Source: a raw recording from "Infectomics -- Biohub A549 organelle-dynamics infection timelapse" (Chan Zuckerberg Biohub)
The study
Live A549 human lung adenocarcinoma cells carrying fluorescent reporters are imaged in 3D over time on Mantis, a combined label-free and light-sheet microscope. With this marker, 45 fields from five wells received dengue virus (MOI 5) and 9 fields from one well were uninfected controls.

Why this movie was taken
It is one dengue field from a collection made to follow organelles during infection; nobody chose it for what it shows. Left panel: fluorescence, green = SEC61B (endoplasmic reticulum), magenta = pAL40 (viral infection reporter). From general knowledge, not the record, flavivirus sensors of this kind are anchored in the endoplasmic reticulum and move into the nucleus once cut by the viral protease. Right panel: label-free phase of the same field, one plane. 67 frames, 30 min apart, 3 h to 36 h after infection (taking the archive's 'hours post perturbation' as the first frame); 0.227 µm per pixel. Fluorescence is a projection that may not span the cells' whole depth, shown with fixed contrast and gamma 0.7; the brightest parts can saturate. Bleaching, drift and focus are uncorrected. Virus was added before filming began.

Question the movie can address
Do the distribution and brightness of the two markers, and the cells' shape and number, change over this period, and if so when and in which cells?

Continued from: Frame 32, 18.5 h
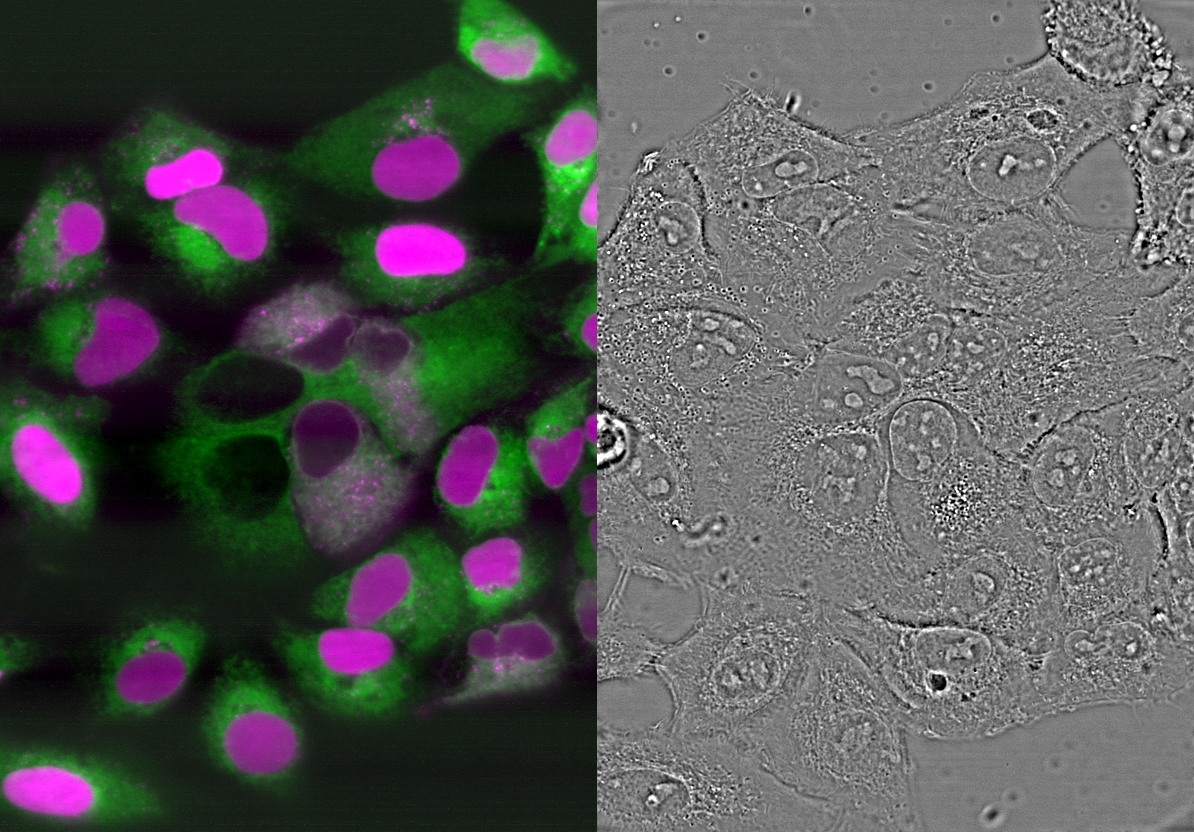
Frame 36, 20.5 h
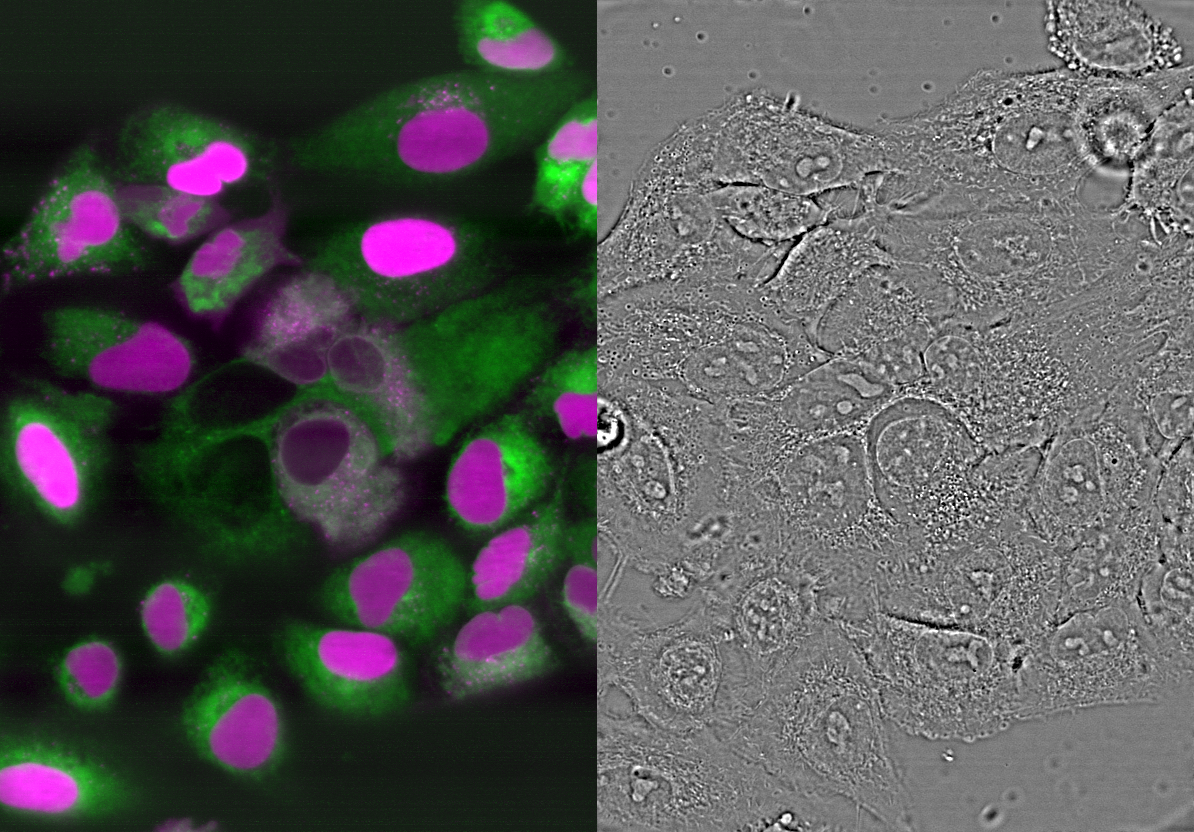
Released reporter keeps behaving like a soluble protein as infected cells divide. The flat, moderately activated cell at the lower left of the island rounds up at 19.5 h, its pAL40 spreading through the body, and by 20.0 h two daughters already hold it in their nuclei. In the upper cluster, the lower activated cell loses its smooth nucleus by 20.0 h, and pAL40 reaches margins that contain little SEC61B. That fits cleavage from the ER better than reporter still tethered there. By 20.5 h its two daughters are refilling their nuclei, with haze still outside.

The dim, lobed nucleus formed by the reporter-rich cell at the lower right brightens gradually, gaining about 70% between 18.5 and 20.5 h and reaching about twice its cytoplasm. This cell was therefore not lastingly resistant; slow cleavage after mitosis probably explains it better than rapid re-import. The resistant cells beside the binucleate cell remain dim. Vacuoles in the lower activated cell collapse to remnants by 20.0 h and are gone by 20.5 h without cell death, so they were not a terminal sign.

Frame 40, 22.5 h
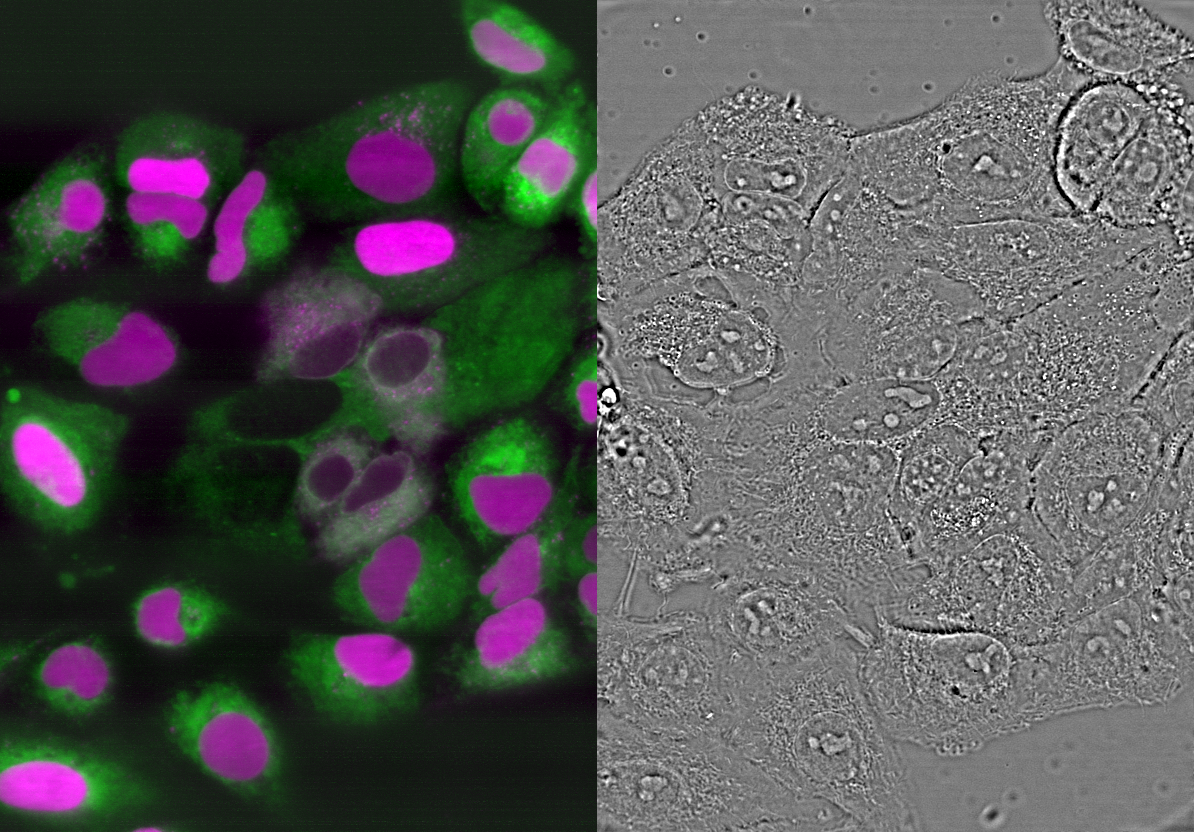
The remaining reporter-rich cell beside the binucleate cell repeats its neighbour's mitotic test with the same result. It rounds up by 21.0 h with an irregular ER-free centre, splits by 21.5 h and rebuilds two nuclei by 22.0 h, which stay dim in pAL40 through 22.5 h. Its reporter therefore probably remains ER-tethered, whereas the upper activated cell's daughters refilled their nuclei by 21.0 h.

Those two daughters also rebuild their mother's dense mass of SEC61B beside the nucleus by 21.0 to 21.5 h. The cell to the right of the binucleate cell now shows one too, and its nucleus caves in toward it. In other work, Zika virus draws ER into large perinuclear clusters that hold replication proteins and viral RNA [PMC10754076], so this may be ER remodelling. Uninfected cells of this collection can also show bright ER beside a flattened or creased nucleus, so crowding or cell shape could do it, and SEC61B cannot show replication sites.

A rounded cell above the sheet's upper right settles into it between 21.0 and 22.5 h, with pAL40 already nuclear, so it was alive rather than debris.

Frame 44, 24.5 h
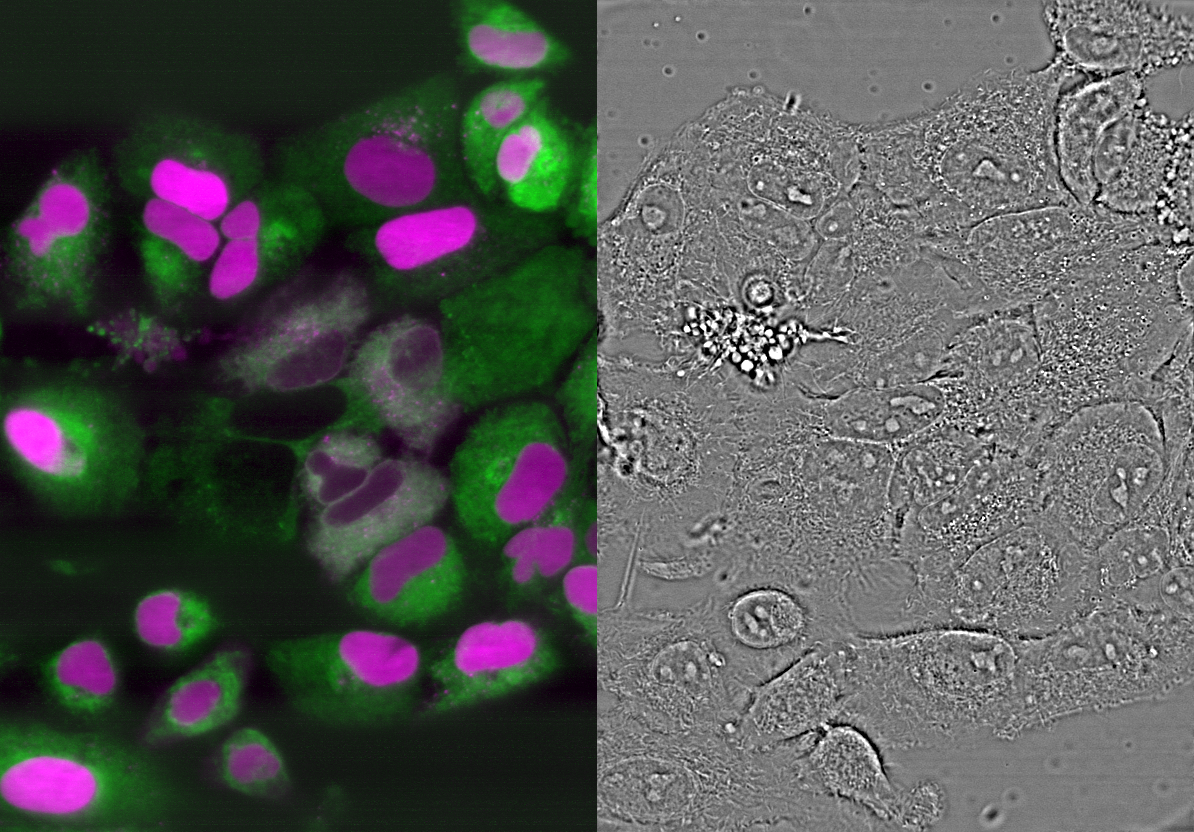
A second reporter-activated cell dies, in the same rapid way as the first. This cell, left of the binucleate cell, is still flat with a broad, indented nucleus at 23.0 h. By 23.5 h it has shrunk into SEC61B-containing blebs around a compact pAL40 nucleus. At 24.0 h pAL40 lies in separate round fragments, and it has largely faded by 24.5 h. Nuclear condensation then fragmentation fits apoptosis, possibly virus-induced, but other activated cells survive.

An activated cell near the sheet's lower edge is flat at 23.5 h, rounded with dispersed pAL40 at 24.0 h, and two daughters with refilled nuclei by 24.5 h.

The cell right of the binucleate cell now spreads its dense SEC61B mass again and its nucleus becomes oval, which weakens my suggestion of early ER remodelling. One nucleus in the still-dim lower pair also becomes deeply lobed, so lobing does not require reporter activation. In the upper cluster, an activated nucleus pinches nearly in two without mitotic rounding or reporter dispersal, so it is not dividing normally.

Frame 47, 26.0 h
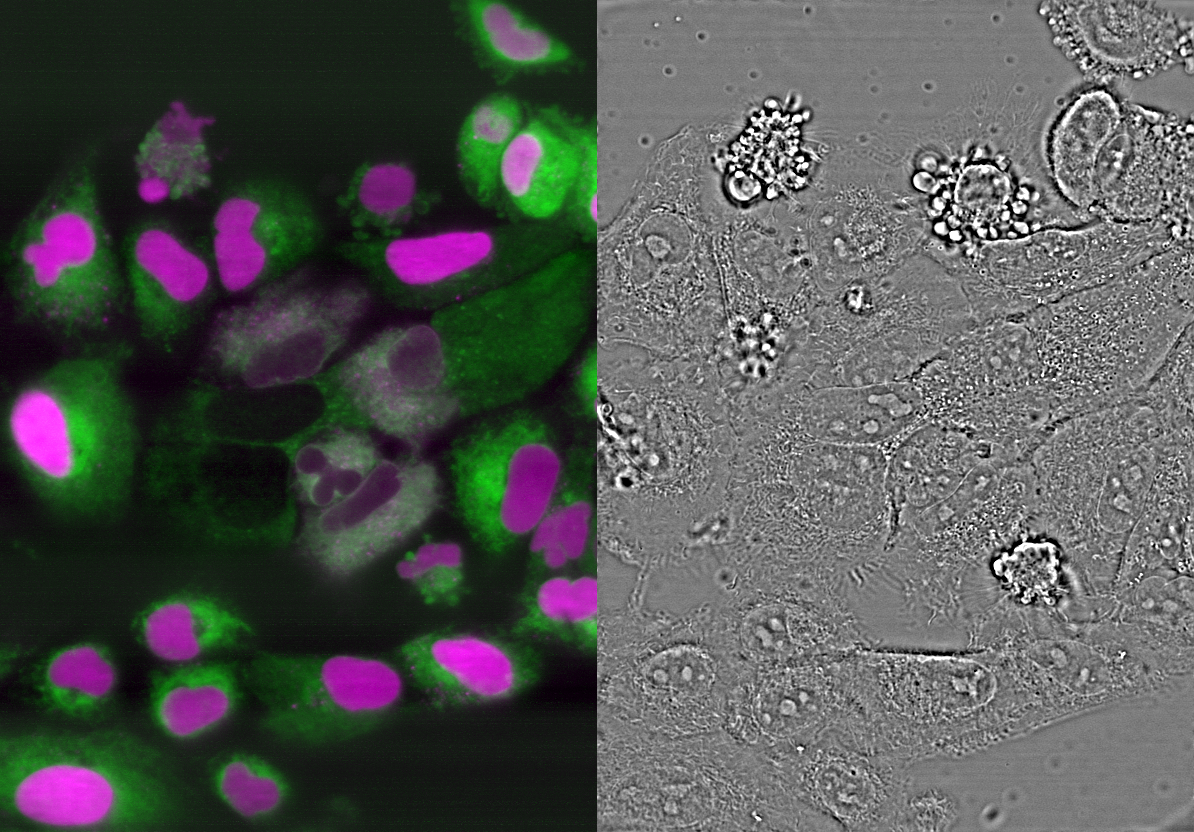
Death now speeds up: three reporter-activated cells collapse within an hour, against two in the previous 22 h. The upper cluster's brightest cell is flat at 25.0 h. By 25.5 h it is blebbing with a shrunken nucleus, and by 26.0 h it is a ball of SEC61B-containing blebs with one dense pAL40 body and diffuse pAL40 outside it. The large upper-margin cell and the cell below the dim pair still look flat at 25.5 h but are blebbing by 26.0 h, the first around a compact round nucleus, the second around a broken one. This fits apoptosis.

All five deaths so far struck activated cells, while the dim-nucleus cells survive, consistent with virus-induced killing, though they are few. Nuclear brightness does not predict timing: two of the three were only moderate, and brighter neighbours persist.

The pinched nucleus broadens again at its waist, so that was reversible deformation. One dim cell's nucleus lobes further without blebbing. The latest mitotic daughters flatten normally.

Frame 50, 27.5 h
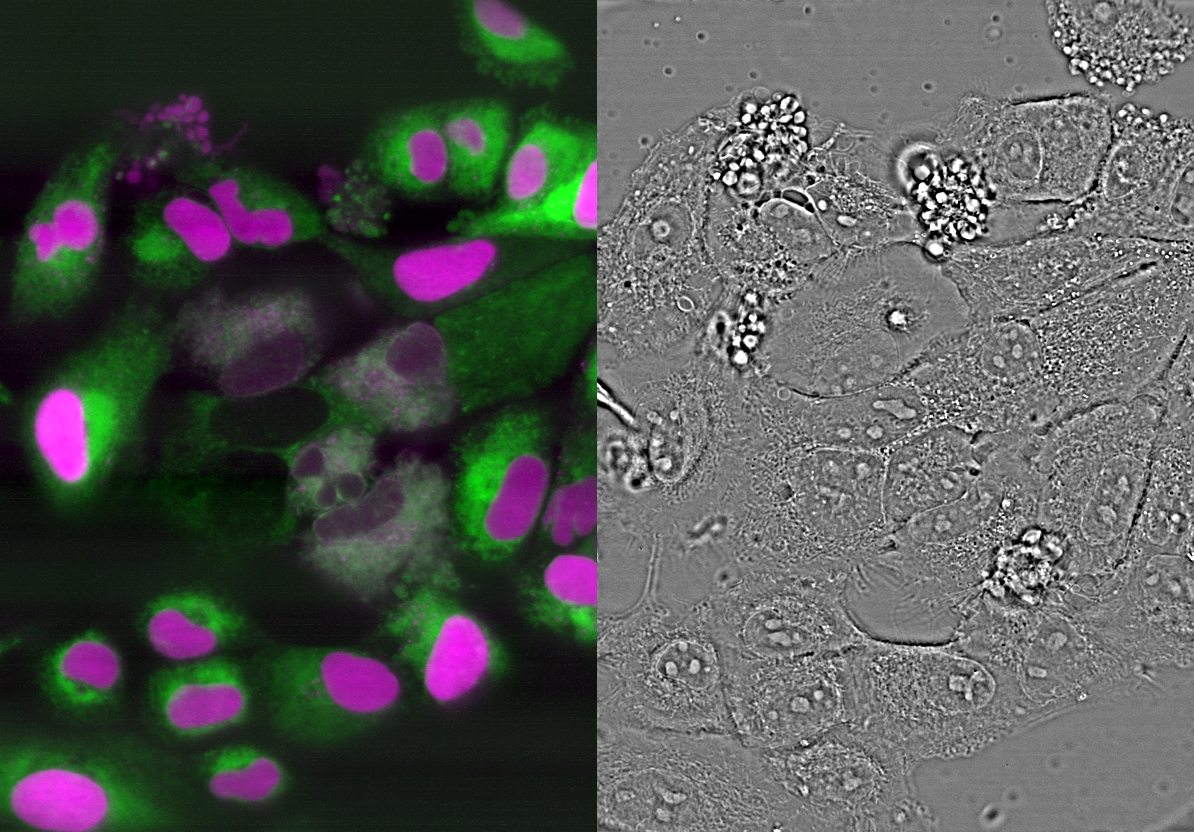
The three cells that began dying by 26.0 h now break down further, which strengthens the reading of apoptosis. In the upper-margin cell, the compact pAL40 nucleus becomes separate round bodies beside its SEC61B-rich blebs by 26.5 h, and these fade by 27.5 h. The upper-cluster cell also breaks into small pAL40 bodies, while the lower cell loses most reporter by 27.0 h. No sixth death is clear, so the burst has paused.

Survivors remain motile: the rounded activated cells at the upper right flatten by 27.0 h and spread toward the dying margin cell. The uppermost dim-nucleus cell has a broad, smooth margin extending beyond its ER, probably a thin lamella occupying vacated space. The dim nuclei still show no activation.

In two activated cells, SEC61B becomes denser beside the nucleus, and vacuoles appear around one such mass. ER remodelling by dengue is possible, but similar clustering reversed earlier. The pinched nucleus constricts and bends again without mitosis, so its recovery was temporary.

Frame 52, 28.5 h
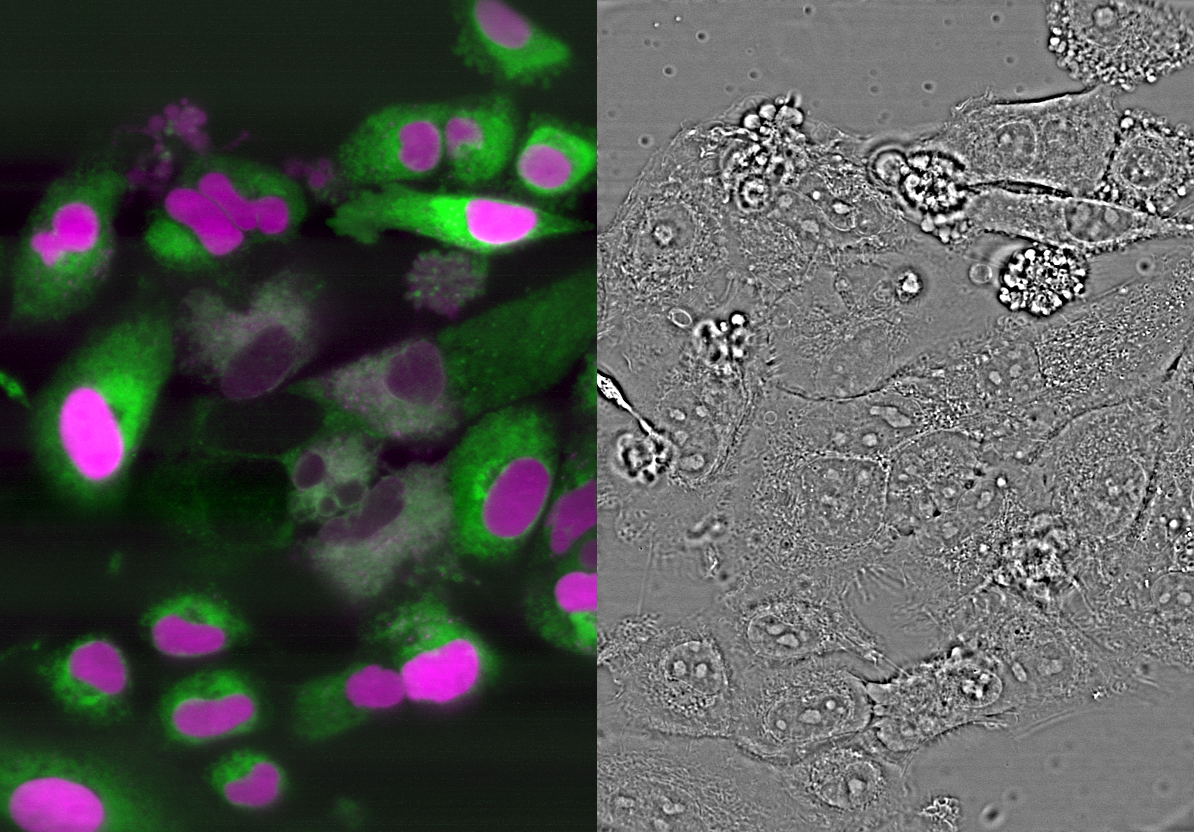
Reporter-activated cells resume dying after a one-hour pause. The sixth casualty is the spread cell with a bright pAL40 nucleus above the dim-nucleus cells. At 28.0 h its nucleus is smaller and ragged on one side, with pAL40 trailing into the cytoplasm, so the nuclear envelope is probably failing. By 28.5 h the cell is a rounded cluster of blebs holding SEC61B puncta, and pAL40 is spread evenly and faintly through the whole cluster. Several earlier deaths passed through dense pAL40 bodies; here the soluble reporter left the nucleus and mixed through the cell before or during blebbing. It is still held within the cluster's outline, so the outer membranes have probably not yet failed, although some may have leaked and rounded material could lie outside the projected depth.

All six deaths have struck activated cells, while the dim-nucleus cells stay attached and unactivated. A SEC61B-rich activated cell crawls inward beside the dying cell with a ruffled leading edge; it was already advancing at 27.5 h, so death did not start its migration. Near the lower edge, one activated cell's nucleus shrinks as its neighbour presses in, from overlap, crowding or early death.

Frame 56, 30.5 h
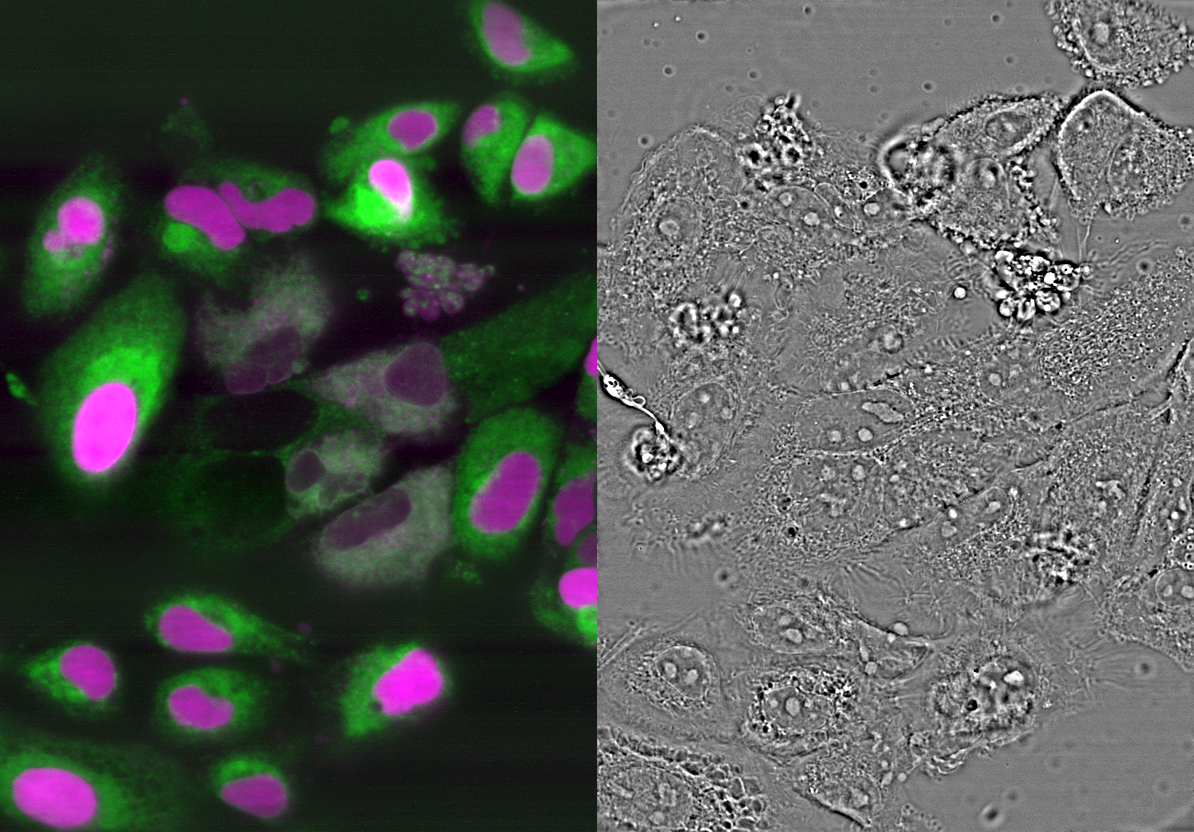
A seventh activated cell has probably died. Near the lower edge, the small pAL40 nucleus pressed by its neighbour disappears between 28.5 and 29.0 h together with its SEC61B, leaving only faint reporter haze. This favours early death over simple crowding. Phase-dense round material over the neighbour could be its corpse, overlying it or engulfed, while that neighbour stays attached and its nucleus becomes ragged by 30.5 h.

The sixth casualty breaks into discrete bodies by 29.5 h that still hold pAL40 and SEC61B puncta at 30.5 h, two hours after it rounded up. Packaging in apoptotic bodies with intact membranes fits this well.

The SEC61B-rich cell stops advancing: it pulls in its long body by 29.5 h, and dense ER packs against a bright, increasingly deformed nucleus. Thickening would brighten both markers in projection, so this may be contraction, stress or approaching death. The dim nuclei crease and change shape but remain unactivated.

